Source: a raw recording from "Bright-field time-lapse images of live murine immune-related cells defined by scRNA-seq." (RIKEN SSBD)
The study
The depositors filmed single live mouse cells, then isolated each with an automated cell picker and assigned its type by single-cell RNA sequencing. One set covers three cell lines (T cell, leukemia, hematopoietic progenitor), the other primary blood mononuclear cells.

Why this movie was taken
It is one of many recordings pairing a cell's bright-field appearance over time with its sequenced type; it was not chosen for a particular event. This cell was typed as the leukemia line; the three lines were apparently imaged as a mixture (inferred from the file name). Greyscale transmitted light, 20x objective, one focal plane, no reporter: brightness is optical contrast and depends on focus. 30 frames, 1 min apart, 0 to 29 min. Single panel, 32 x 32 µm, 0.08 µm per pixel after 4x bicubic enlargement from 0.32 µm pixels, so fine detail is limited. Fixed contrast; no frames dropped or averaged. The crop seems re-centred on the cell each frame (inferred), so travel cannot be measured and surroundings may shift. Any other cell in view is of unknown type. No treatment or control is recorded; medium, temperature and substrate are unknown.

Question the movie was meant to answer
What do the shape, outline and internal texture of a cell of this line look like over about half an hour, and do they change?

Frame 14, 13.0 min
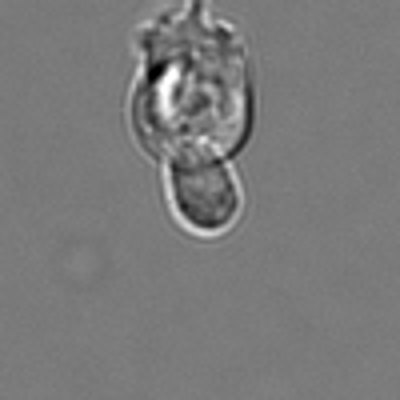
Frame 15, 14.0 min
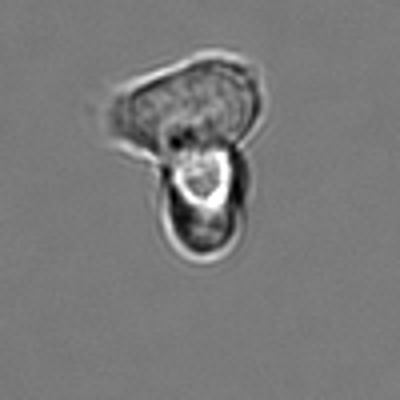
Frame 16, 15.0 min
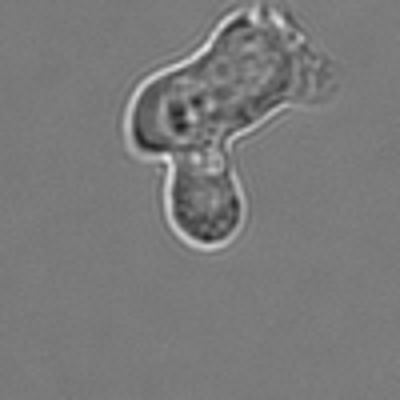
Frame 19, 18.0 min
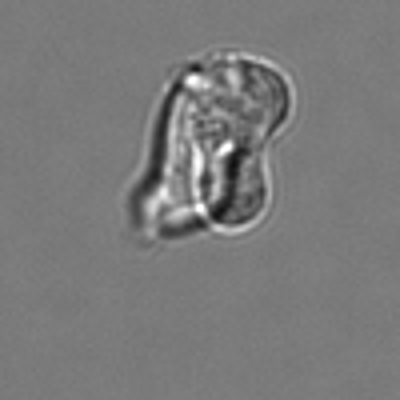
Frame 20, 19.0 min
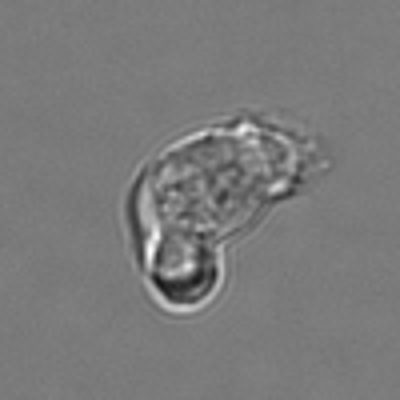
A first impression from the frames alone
Raised, strongly refracting protrusions twice appear to tip backward over the lobe and vanish within a minute. A steep streak in the body at 13 min is followed by a bright U lying over the lobe at 14 min, gone at 15 min. A refracting ball about 7 µm across at 17 min is followed by a thick arm alongside and across the lobe at 18 min, and a rounded edge inside the lobe at 19 min, gone at 20 min. Both sequences end at the rear. Unattached dorsal protrusions swept backward by rearward cortical flow would do this, and such flow can also drive amoeboid crawling (established for other cells; applied here by inference). It would also explain the intermittent dark lines at the neck without a second cell. One-minute sampling cannot prove that the same structure moved.

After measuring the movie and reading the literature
Raised folds twice lie over a cell's tail
In one crawling mouse leukemia cell, two of nine bouts of strongly light-bending folds end with a structure lying over the trailing knob that is gone by the next picture or two, but one picture a minute cannot show that the same fold travelled there, and the rest of the movie shows no backward drift.

What cannot be established comes first. Whether one fold tips backward needs images seconds apart, and whether cortical flow carries it needs surface beads or an actin label; neither exists here. The test that could be run, rearward motion of refracting patches outside the two chosen episodes, found none: 4 of 9 adjacent pairs rearward, mean -0.06 um, or 6 of 11, mean -0.63 um, at a lower threshold. Only 2 of 9 bouts of strong refraction end over the lobe.

The two episodes themselves are real. This leukemia cell has a smooth, persistent lobe and a body that throws out tall-looking folds. Grey-level variation at the lobe centre is 54 at 14 min and 53 at 19 min, 27 at 18 min, and 11-21 in the other 27 frames, and survives shifting the hand-marked centre. The overlay is absent at 15 and 20 min. The ball at 17 min is about 7 um across. The data are single-plane, unprojected and unaveraged; clipping and enlargement can alter brightness but not create these shapes.

The moving crop can be undone, because the faint background registers between frames (78 of 84 pairs). The body advances away from the lobe in 27 of 29 intervals and the lobe follows in 29 of 29. The lobe is thus the trailing end, which supports 'both end at the rear'. The background may be camera-fixed, so small stage or fluid drift cannot be ruled out.

In the first episode the bright structure drops from 8.8 to 2.9 um ahead of the lobe, yet relative to the background it moved about 6 um forward while the body lunged 11.3 um: lag suffices. In the second, ball and arm tip differ by about 5 um rearward even against the background, but the arm may be a new extension.

Two readings are nearly level: folds that lag to the rear and are resorbed, about 0.45, and separate folds arising in place, about 0.40. Tilting of the neck or lobe takes 0.10. Active rearward flow is at most 0.1.

Five other movies show no equivalent, and only two of them are clearly lobed. No source paper was found. The nearest known result is HL-60 cells whose free-standing sheets travel front to back over the dorsal surface (PMC5614560). In Dictyostelium, side bumps reach the rear in about a minute (PMC3212573), and projections lag without surface flow (PMC3770602). What is left as new is small: a thick fold over a uropod-like lobe, twice, in one mouse leukemia cell.

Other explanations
1. Separate folds arise in place and last a minute or less: about 0.40, nearly equal. For: folds appear at front, side and rear; 7 of 9 bouts never reach the lobe; no bias outside the chosen window. Against: continuity of ball, arm and edge.
2. The neck or lobe tilts or buckles out of focus: about 0.10. For: the 14 min U has about the lobe's width and coincides with the largest body step (11.3 um). Against: the lobe tip stays sharp; at 18 min a separate arm lies beside it.
3. Overlying second cell or debris: about 0.03. Against: no object is seen to leave; outline area 172-231 um2 throughout and 187-196 at 17-20 min. A small out-of-focus sphere at the front at 20 min was not identified.
4. Processing: about 0.02. One focal plane, no projection or averaging. Cropping and re-centring could fake travel, so it was undone. Bicubic enlargement, fixed contrast and clipping (up to 290 bright pixels) can exaggerate brightness but cannot make a U, ball or arm; defocus rings can change apparent size.
Active rearward cortical flow, the first reader's mechanism, is a sub-case of the best explanation, about 0.1. The first event needs only passive lag; the arm at 18 min could be a new extension.

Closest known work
Nearest: PMC5614560 (opened, passages read). Lattice light-sheet of HL-60 neutrophil-like cells: many pseudopodial sheets travel across the dorsal surface front to back, or side to side, most never touching the coverslip. Same: unattached raised protrusions on a leukemia-derived amoeboid cell. Differs: human myeloid cells, 3D fluorescence, continuous tracking, thin lamellae.
PMC3212573 (opened, passages): Dictyostelium pseudopods become side bumps found at the rear after about 1 min; stationary on substrate in walking cells, rearward at about 13 um/min in tail-attached cells. Same timing and fate; different species, lateral bumps.
PMC3770602 (opened, passages): projections stay still on the substrate while marked surface advances with the cell, so rearward projections do not prove surface flow.
PMC12148041 (opened, passages): actin waves travelling rearward in fly fat body cells; cites rearward cortical flow in swimming T lymphocytes and macrophages.
PMC9763939 (opened, passages): B-leukemia lines with uropods; no rearward dorsal folds in passages read.
Left as new: only a thick fold seen over a uropod-like lobe in one mouse leukemia cell, twice.

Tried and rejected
A general rearward sweep was tested in cell and background frames, inside and outside the window: no bias outside it, forward on average against the background. The test tracks a contrast-weighted centroid, so merging or new folds can move it; for example 19-20 min reads +7.4 um forward as the overlay vanishes and a front fold appears. No movie with a known rearward-moving fold was available as a positive control, so its null result is weak.
Tests needed but impossible here: 1-5 s sampling for identity, z-stacks for height, surface beads or an actin label for flow.
Gain-4 viewing was uninformative. Registration links broke in plate14_43 and plate9_46, whose later absolute paths were not used; a steady drift of about 9.5 um/min in plate9_46 warns of flow or stage drift and that the background may be camera-fixed. The main cell reverses course along its own axis, which a steady drift would not give. The first, range-limited registration gave a poor 3-4 min match (c=0.23), superseded by a check. The claim about dark neck lines was not tested.

